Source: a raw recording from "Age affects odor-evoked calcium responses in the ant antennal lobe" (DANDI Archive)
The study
The authors image calcium in the antennal lobe of clonal raider ants (Ooceraea biroi) to ask whether odour coding differs between young, nurse-like ants (about two weeks old) and older, forager-like ants (about two months old). Ants received five general odorants and two alarm pheromones at 3% or 48% in paraffin oil, or the solvent alone.

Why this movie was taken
It is one trial of that collection, not chosen for what it shows. A living 16-day-old clonal line B worker received 48% 4-methyl-3-heptanone (alarm pheromone), triggered from 2.4 to 7.4 s. GCaMP6s in Orco-positive olfactory sensory axons reports calcium in glomeruli of the right antennal lobe (up lateral, right anterior). Two-photon; 40 volumes, 1.21 s apart, 0 to 47.18 s; 0.385 µm per pixel. Top row: mean of 4 planes 25-70 µm deep; bottom: mean of 4 planes 85-130 µm deep; other planes are not shown. Left: fluorescence, contrast set per row. Right: dF/F against the first 3 volumes (dark grey no change, brighter a rise, black a fall). Planes were aligned in x and y only; depth motion can cause flicker or mottling, and bleaching is uncorrected.

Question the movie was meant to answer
Does calcium in the lobe change around the odour, and if so where, when and for how long?

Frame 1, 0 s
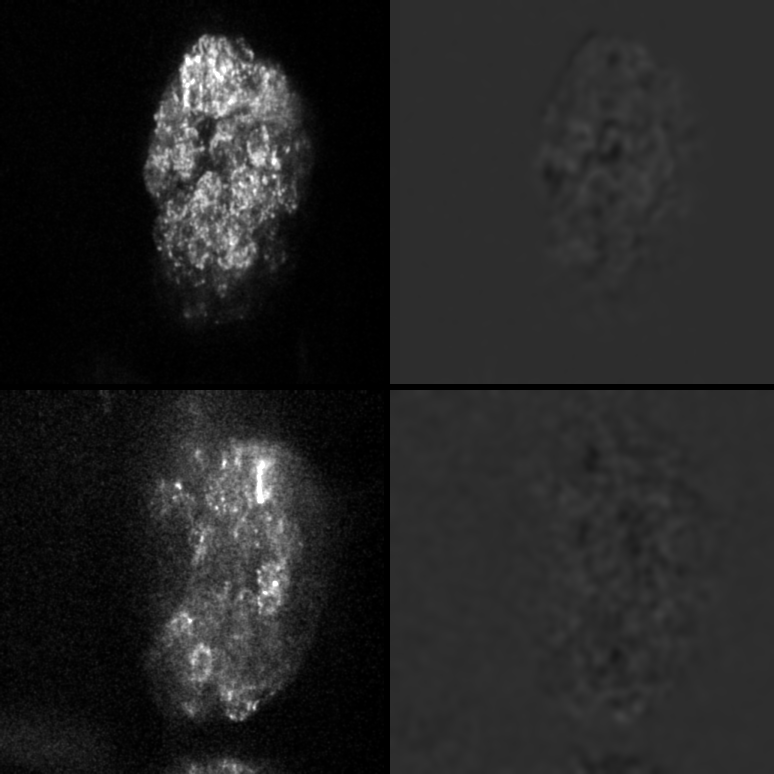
The sensory axons of the right antennal lobe are at rest, before the odour is triggered at 2.4 s. Olfactory neurons in the antenna carry odorant receptors paired with Orco, forming cation channels. When an odorant opens them, the neurons fire, spikes reach the lobe, and calcium enters the axon terminals, where GCaMP6s reports it. In insects, axons sharing a receptor generally converge on one glomerulus, passing signals to projection neurons and local interneurons, both unlabelled here. Clonal raider ants have about 500 glomeruli, so this trial asks which few, or how many, receive input evoked by an alarm pheromone.

In the shallow planes, labelled terminals pack into tightly abutting glomeruli, with darker gaps between some clusters. Deeper, glomeruli lie mainly around the rim of a dim core, probably unlabelled neurites; one posterior glomerulus is ring-shaped, suggesting that its sensory terminals occupy an outer shell. The intense rod on the lateral, anterior side may be an axon bundle, and the patch beyond the medial edge is possibly the opposite lobe.

Resting fluorescence reflects axon density and GCaMP6s level as well as calcium, so brighter glomeruli are not necessarily more active. The dF/F is nearly flat, with only faint mottling, as expected for a volume included in its own baseline.

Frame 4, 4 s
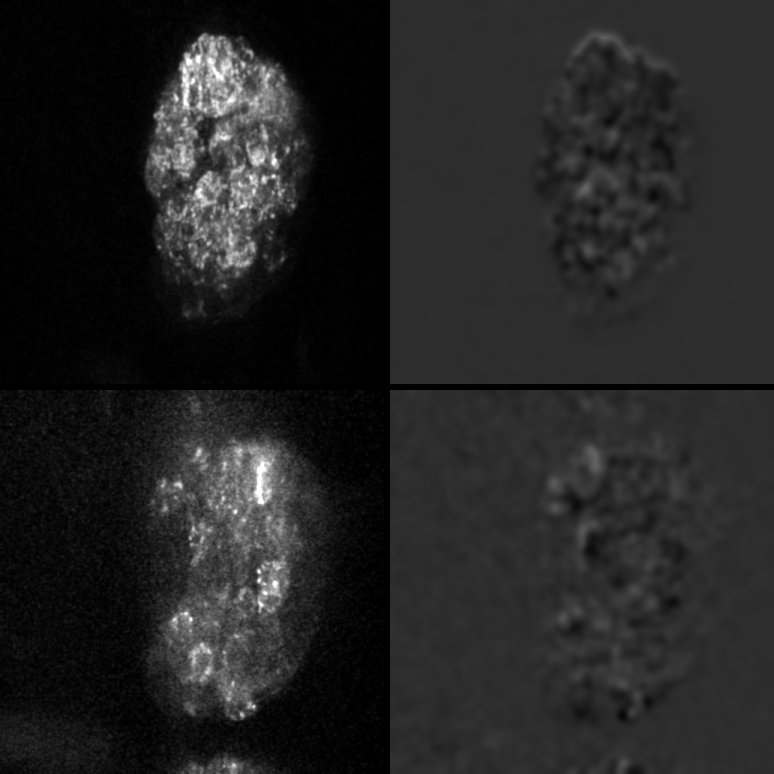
The sensory axons show no clear odour-evoked calcium response yet, although the odour was triggered just over a second ago. Odour must still travel to the antenna, open the receptor channels and drive spikes into the terminals before GCaMP6s brightens, so a delay here is plausible and doesn't show that these neurons are insensitive to the pheromone.

The strongest candidates are small terminal clusters at the lateral, posterior edge of the deep planes. They brighten slightly in the volume near the trigger and more now, but dark patches lie beside them and their puncta have rearranged, so the lobe has probably shifted in depth. A rounded glomerulus in the middle of the shallow planes also stands out more, amid similar bright and dark mottling, while the lateral margin gains a thin bright rim, as tissue displacement would produce. Input to a responding glomerulus should instead brighten much of its terminal field and persist over several volumes.

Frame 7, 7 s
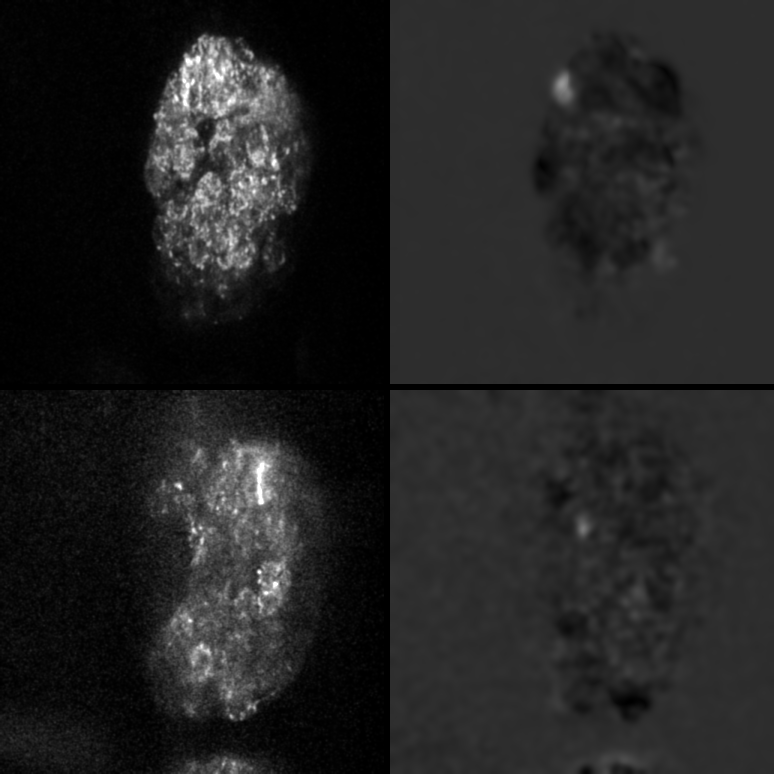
Sensory axons at the posterior-lateral edge of the shallow planes are now responding to the stimulus. Their terminals begin to brighten about 3.6 s after the trigger, jumping by about 40% in one volume while the tissue around them keeps its pattern, and brighten further in the next. A rise confined to one rounded area about 12 µm long fits calcium entering a single glomerulus as its receptor neurons fire; displacement should have altered the neighbours too. The delay includes odour delivery, so it isn't neuronal latency alone.

A ring-shaped glomerulus at the anterior-medial edge of the shallow planes is also starting to brighten, faintly but within the odour period, so it is probably a second input. A small spot at the posterior edge of the deep planes is less certain: it appears only now, as the lobe settles out of its earlier mottling, where displacement contrast was seen before.

The lateral, posterior clusters flagged at 4 s have faded, supporting movement over response there. Most glomeruli show no rise, consistent with the sparse alarm-pheromone responses reported previously in this species. Several areas darken, including a broad anterior-lateral patch; reduced firing or presynaptic inhibition could lower terminal calcium, but depth shift and bleaching are not excluded.

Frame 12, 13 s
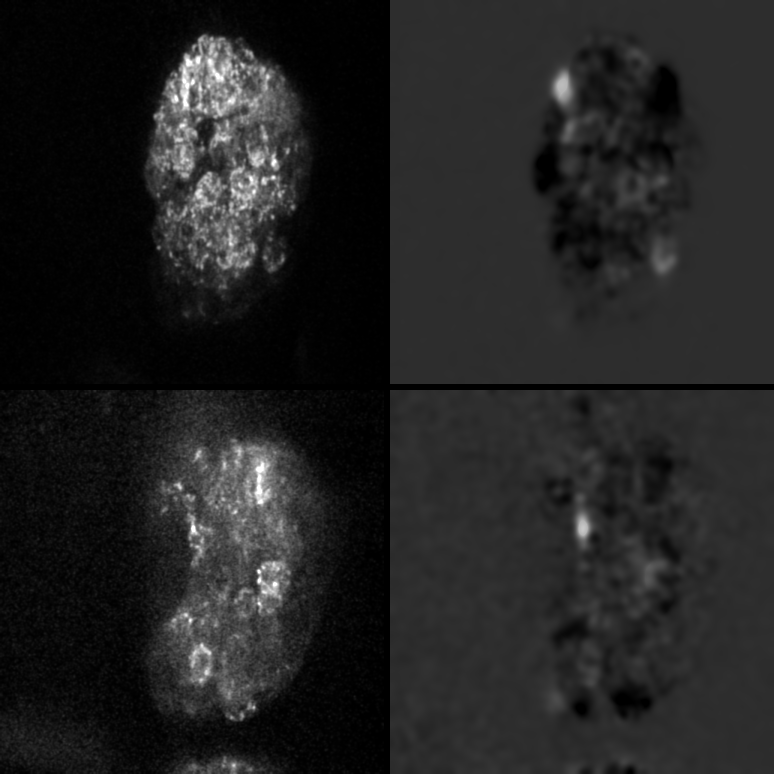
Sensory axons in the posterior-lateral shallow glomerulus are near the top of their response at 13 s, more than 5 s after the odour command ended. The rise keeps growing after offset, to roughly double resting fluorescence, and then levels off. The glomerulus fills out as one rounded terminal field, as expected for calcium. GCaMP6s decays over roughly a second or two, so a response this long needs continued calcium entry, perhaps because odour lingers or the receptor neurons keep firing.

The ring-shaped glomerulus at the anterior-medial edge, already faintly brighter at 7 s, has climbed over several volumes. Its terminals brighten along an outline that was visible beforehand, so it too is probably responding, more slowly or with less input. A faint patch on the posterior-medial rim of the deep planes also rises, though it is too dim to be sure of.

The posterior spot in the deep planes persists and strengthens, but its puncta have rearranged since rest. The lobe is probably drifting in depth as well: the deep rod shortens and blurs, the deep ring sharpens, and dark patches deepen beside brighter ones along the margins. That spot therefore remains uncertain, and the spreading dark areas need not mean inhibition.

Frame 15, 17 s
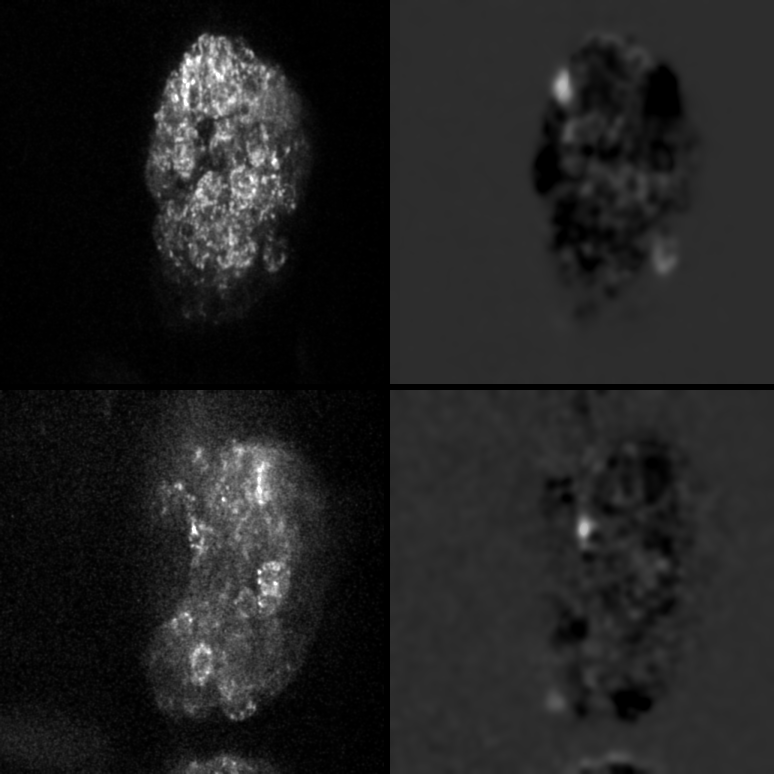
Sensory terminals in the posterior-lateral shallow glomerulus still hold most of their rise at 17 s, nearly 10 s after the odour command ended, having lost only about a tenth of it. Lingering pheromone or continued receptor-neuron firing could sustain calcium entry that long. This area lies on the lobe margin, where resting signal is low and a small depth shift can alter the apparent size of a dF/F rise. Drift alone is nevertheless a poor explanation, because the rise began abruptly within the odour period and its terminals have kept the same arrangement since the peak.

The anterior-medial ring also stays bright, varying only slightly between volumes, so both shallow glomeruli are in a sustained phase. The posterior spot in the deep planes has shortened but remains bright; its changing outline keeps displacement a live alternative there. A weak rise among the deep anterior terminals has faded. Meanwhile, the anterior-lateral dark area widens in both depth ranges. Drift and bleaching could explain this, so it isn't good evidence for presynaptic inhibition. No additional glomerulus shows a clear new response.

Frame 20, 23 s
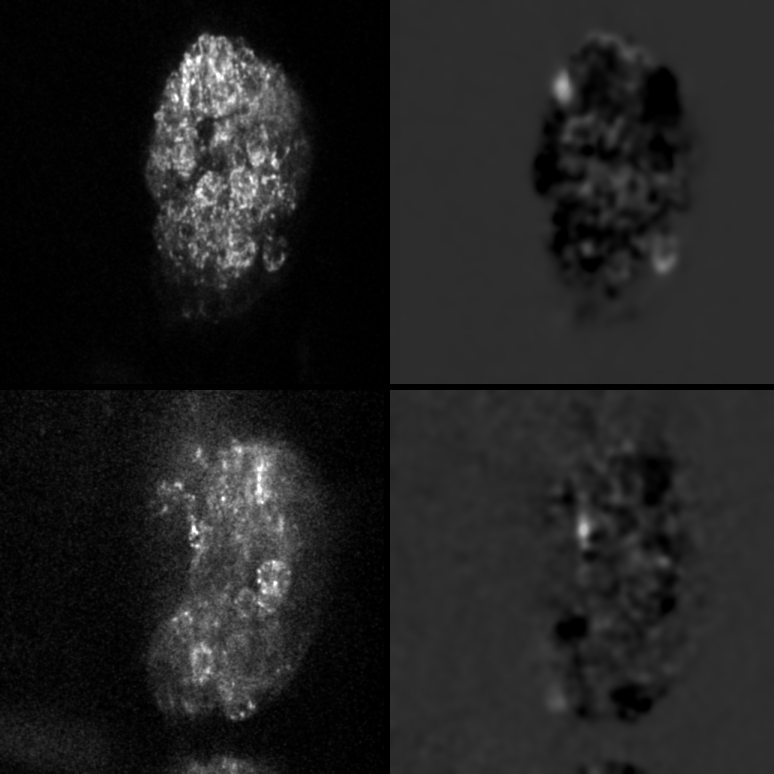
The posterior-lateral shallow terminals are slowly losing their raised signal about 16 s after the odour command ended, while the anterior-medial ring holds its plateau. The posterior-lateral glomerulus has given up roughly a quarter of its peak, a gradual fall far slower than GCaMP6s itself, so calcium entry is probably tapering as pheromone clears or receptor neurons adapt. The ring's lower arc stays bright and defined. Its rise follows the ring's outline, which fits terminals lying in the glomerulus's outer shell; in honeybees, receptor axons from one antennal sensillum type likewise end mainly in the outer regions of glomeruli [PMC4148592]. A different time course in the two glomeruli could reflect different receptors, although depth drift may also shape it.

No new odour response appears. The deep posterior spot lengthens along the margin, the deep ring-shaped glomerulus loses definition, and a posterior-medial dark patch deepens. Together these deep changes probably reflect small depth shifts, with bleaching adding to the darkening, rather than coordinated excitation and inhibition.

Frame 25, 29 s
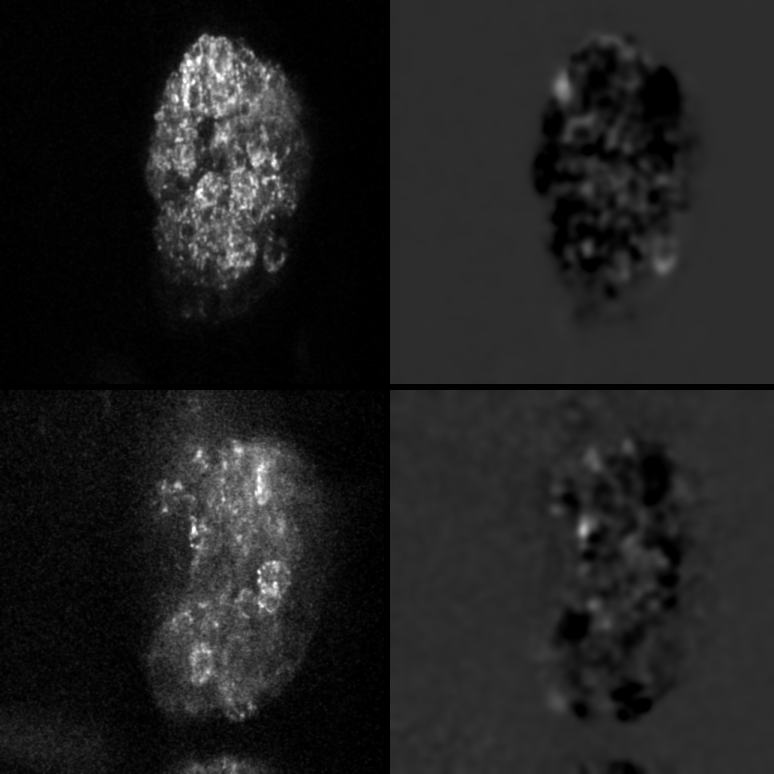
The posterior-lateral terminals of the shallow lobe continue to lose their raised signal, which is now little more than half its peak about 22 s after the odour command ended. The fade is gradual over many volumes. Calcium entry is probably tapering as pheromone clears or receptor-neuron firing falls, because GCaMP6s alone would have decayed much sooner.

The anterior-medial ring, which had held steady, now starts to dim as well, so both shallow glomeruli are recovering, the ring later than its counterpart. The deep posterior spot dims modestly too, while darkening spreads through the shallow lobe and along the deep anterior margin. Bleaching and further depth drift probably add to these falls, since terminals that never responded also lose signal, but that background loss is much smaller than the decline in the responding glomerulus. Faint brightening at the deep lateral, posterior edge lies among terminals that had already shifted around 4 s, so it is probably displacement. No glomerulus shows a convincing new response, and the broad darkening still gives no good evidence of inhibition.

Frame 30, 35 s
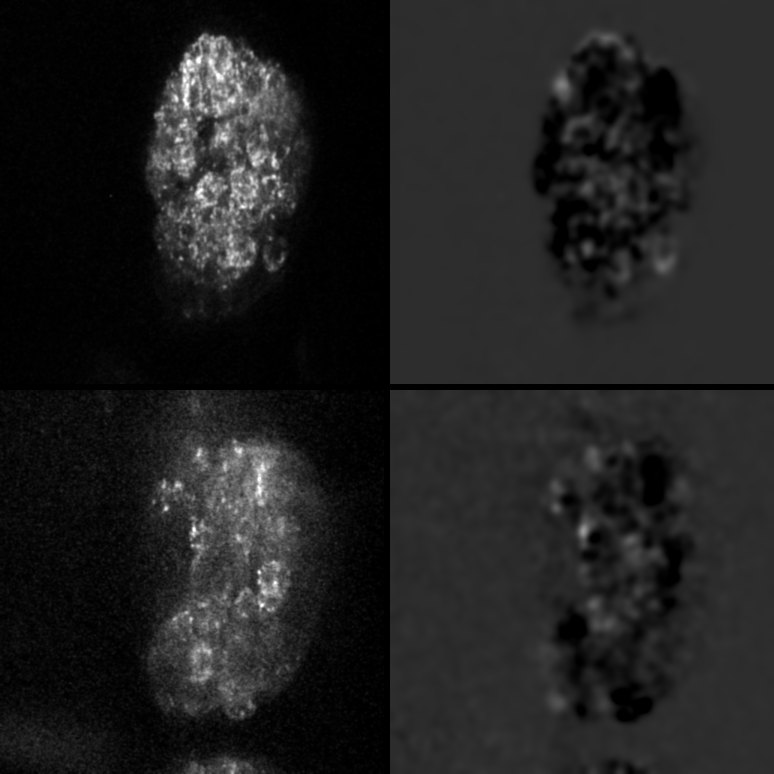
The sensory axons show no new odour response, and the posterior-lateral terminals of the shallow lobe continue to lose their raised signal. By 35 s, nearly 28 s after the odour command ended, about 40% of their peak rise remains. The slow fall fits dwindling calcium entry as pheromone clears or receptor neurons adapt, with bleaching and drift probably contributing. The anterior-medial ring is only slightly dimmer and keeps its outline, so it is recovering in the same direction but later and more slowly.

Deep terminals instead show tissue movement. The posterior spot weakens and recovers between volumes before ending dimmer, while the cluster at the lateral, posterior edge changes its pattern of puncta and turns bright beside a dark patch. At the same time the deep rod narrows and an anterior glomerulus loses part of its filled outline. These paired changes probably reflect small depth shifts. The largest dark areas barely change, giving no sign of rebound from inhibition.

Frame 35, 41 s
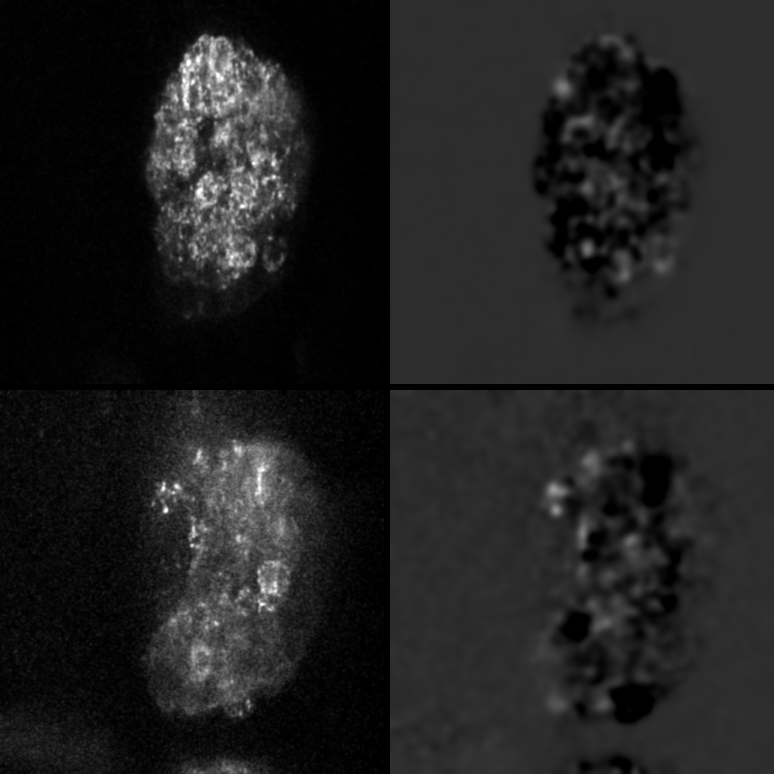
The deep sensory terminals continue to shift in appearance, with no convincing new odour response. The outlying cluster at the lateral, posterior edge brightens steadily to become the strongest rise in the lobe. Because this begins about half a minute after the odour command ended, it is a poor match for direct receptor input, though late spontaneous firing can't be excluded. Its puncta regroup as they brighten, the neighbouring inner cluster fades to a thin streak, the deep rod shortens, and an anterior glomerulus changes from an elongated to a squarer, fuller profile. Together these fit different slices of the axon arbors entering the imaged planes.

The posterior-lateral shallow terminals hold only about a third of their peak rise, changing little since 35 s. The anterior-medial ring fades more clearly, both in fluorescence and in dF/F, while keeping its position and outline, so its calcium is probably falling too. The deep medial dark patch widens and merges; drift and bleaching explain this more readily than inhibition so long after the odour.

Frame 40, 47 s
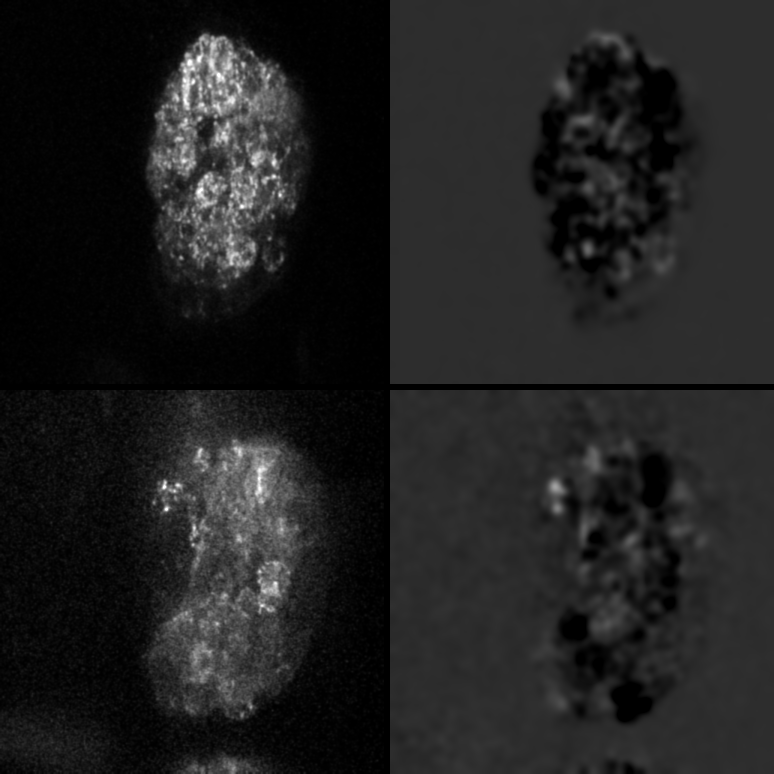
The sensory axons end the trial with no new convincing odour response. The posterior-lateral terminals of the shallow lobe have fallen to about a quarter of their peak rise, almost 40 s after the odour command ended, and the anterior-medial ring dims too without quite reaching baseline. This fits calcium clearing slowly after prolonged input, with bleaching and drift adding to the loss.

The deep lateral, posterior cluster stays bright without climbing further. Nearby structures still shift: the ring-shaped glomerulus blurs, the squarer anterior one changes profile again, and thin bright rims appear along the shallow lateral tip and deep anterior edge. Depth movement therefore remains the likelier source of that cluster's late rise. The large dark areas persist without rebound.

Across the trial, two shallow glomeruli, the posterior-lateral one and the anterior-medial ring, are the best candidates for stimulus-evoked input, because both begin to rise within the odour period. Both also rise in a repeat trial of the same pheromone in this ant, whereas the deep posterior spot and the late lateral cluster do not. The posterior-lateral glomerulus responds to isopropanol as well, so it is not selective for the pheromone, and solvent trials would be needed to exclude a response to the air pulse or the oil.

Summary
In the ant's olfactory system, odorants open receptor-Orco channels, antennal neurons fire, and calcium enters their axon terminals in the antennal lobe, where GCaMP6s reports it. Axons sharing a receptor generally converge on one glomerulus, so odour identity becomes a spatial pattern.

The terminals were near baseline at 0 s and showed no clear response at 4 s. From about 6 s, 3.6 s after the trigger, one glomerulus at the posterior-lateral edge of the shallow lobe brightened. It peaked at 10 to 15 s at roughly twice resting fluorescence, then fell slowly, to about three quarters of its peak rise at 23 s, half at 30 s and a quarter at 47 s. A ring-shaped anterior-medial glomerulus began to brighten at about 7 s, held from 13 to 25 s and then dimmed. A deep posterior spot appeared at 7 s, and a deep lateral-posterior cluster brightened from 35 s. Darkening spread early and persisted. Shifting puncta and glomerular outlines indicate depth drift, which with bleaching probably explains the darkening and the late deep changes.

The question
Yes. Calcium very probably rises around the odour in two shallow glomeruli, the posterior-lateral one and, more weakly and slowly, the anterior-medial ring. Both start within the odour period and stay raised for 30 s or more. Drift is a poor explanation, since the first rise came abruptly while surrounding terminals kept their pattern, and both glomeruli rise again in a repeat trial of this ant. A dim patch on the deep posterior-medial rim also rises in both trials and is a weaker candidate. The deep posterior spot and late lateral cluster do not repeat, so displacement is likelier there. Most of the visible lobe shows no convincing response; unshown planes could differ. In the same ant, isopropanol raises signal across much of the deep lobe and in the posterior-lateral glomerulus too, so the pheromone response is sparse by comparison, but that glomerulus is not selective for it. Without a solvent trial, a response to the air pulse or oil is not excluded.

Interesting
1. The posterior-lateral rise far outlasts the 5 s odour command, falling to half only about 22 s after it ends. The repeat trial is similarly slow, and the same glomerulus also recovers slowly after isopropanol, so lingering odour is a simple explanation; persistent receptor-neuron firing is another. I am fairly confident of the long duration, not of its cause. Measured odour clearance and antennal recordings would separate these.

2. Some glomeruli look like rings, including the responding anterior-medial one at 23 s and the deep posterior one at 0 s. Sensory terminals may occupy a shell around a core of other neurites, as reported for one class of honeybee receptor axons [PMC4148592]. In two trials from outside this ant, a deep anterior ring brightens with the same pheromone; it may be the same glomerulus, but that is a guess. High-resolution stacks with projection and local interneurons co-labelled, registered across ants, would test both ideas.

3. A shallow anterior-lateral patch is already darker at 7 s, during the odour, and never rebounds. It darkens in the repeat trial as well, so it is not random. After isopropanol it first brightens but ends just as dark, which points to slow displacement or bleaching in every trial; confidence in inhibition is low. Solvent trials, depth correction and GABA-receptor blockers would test this.

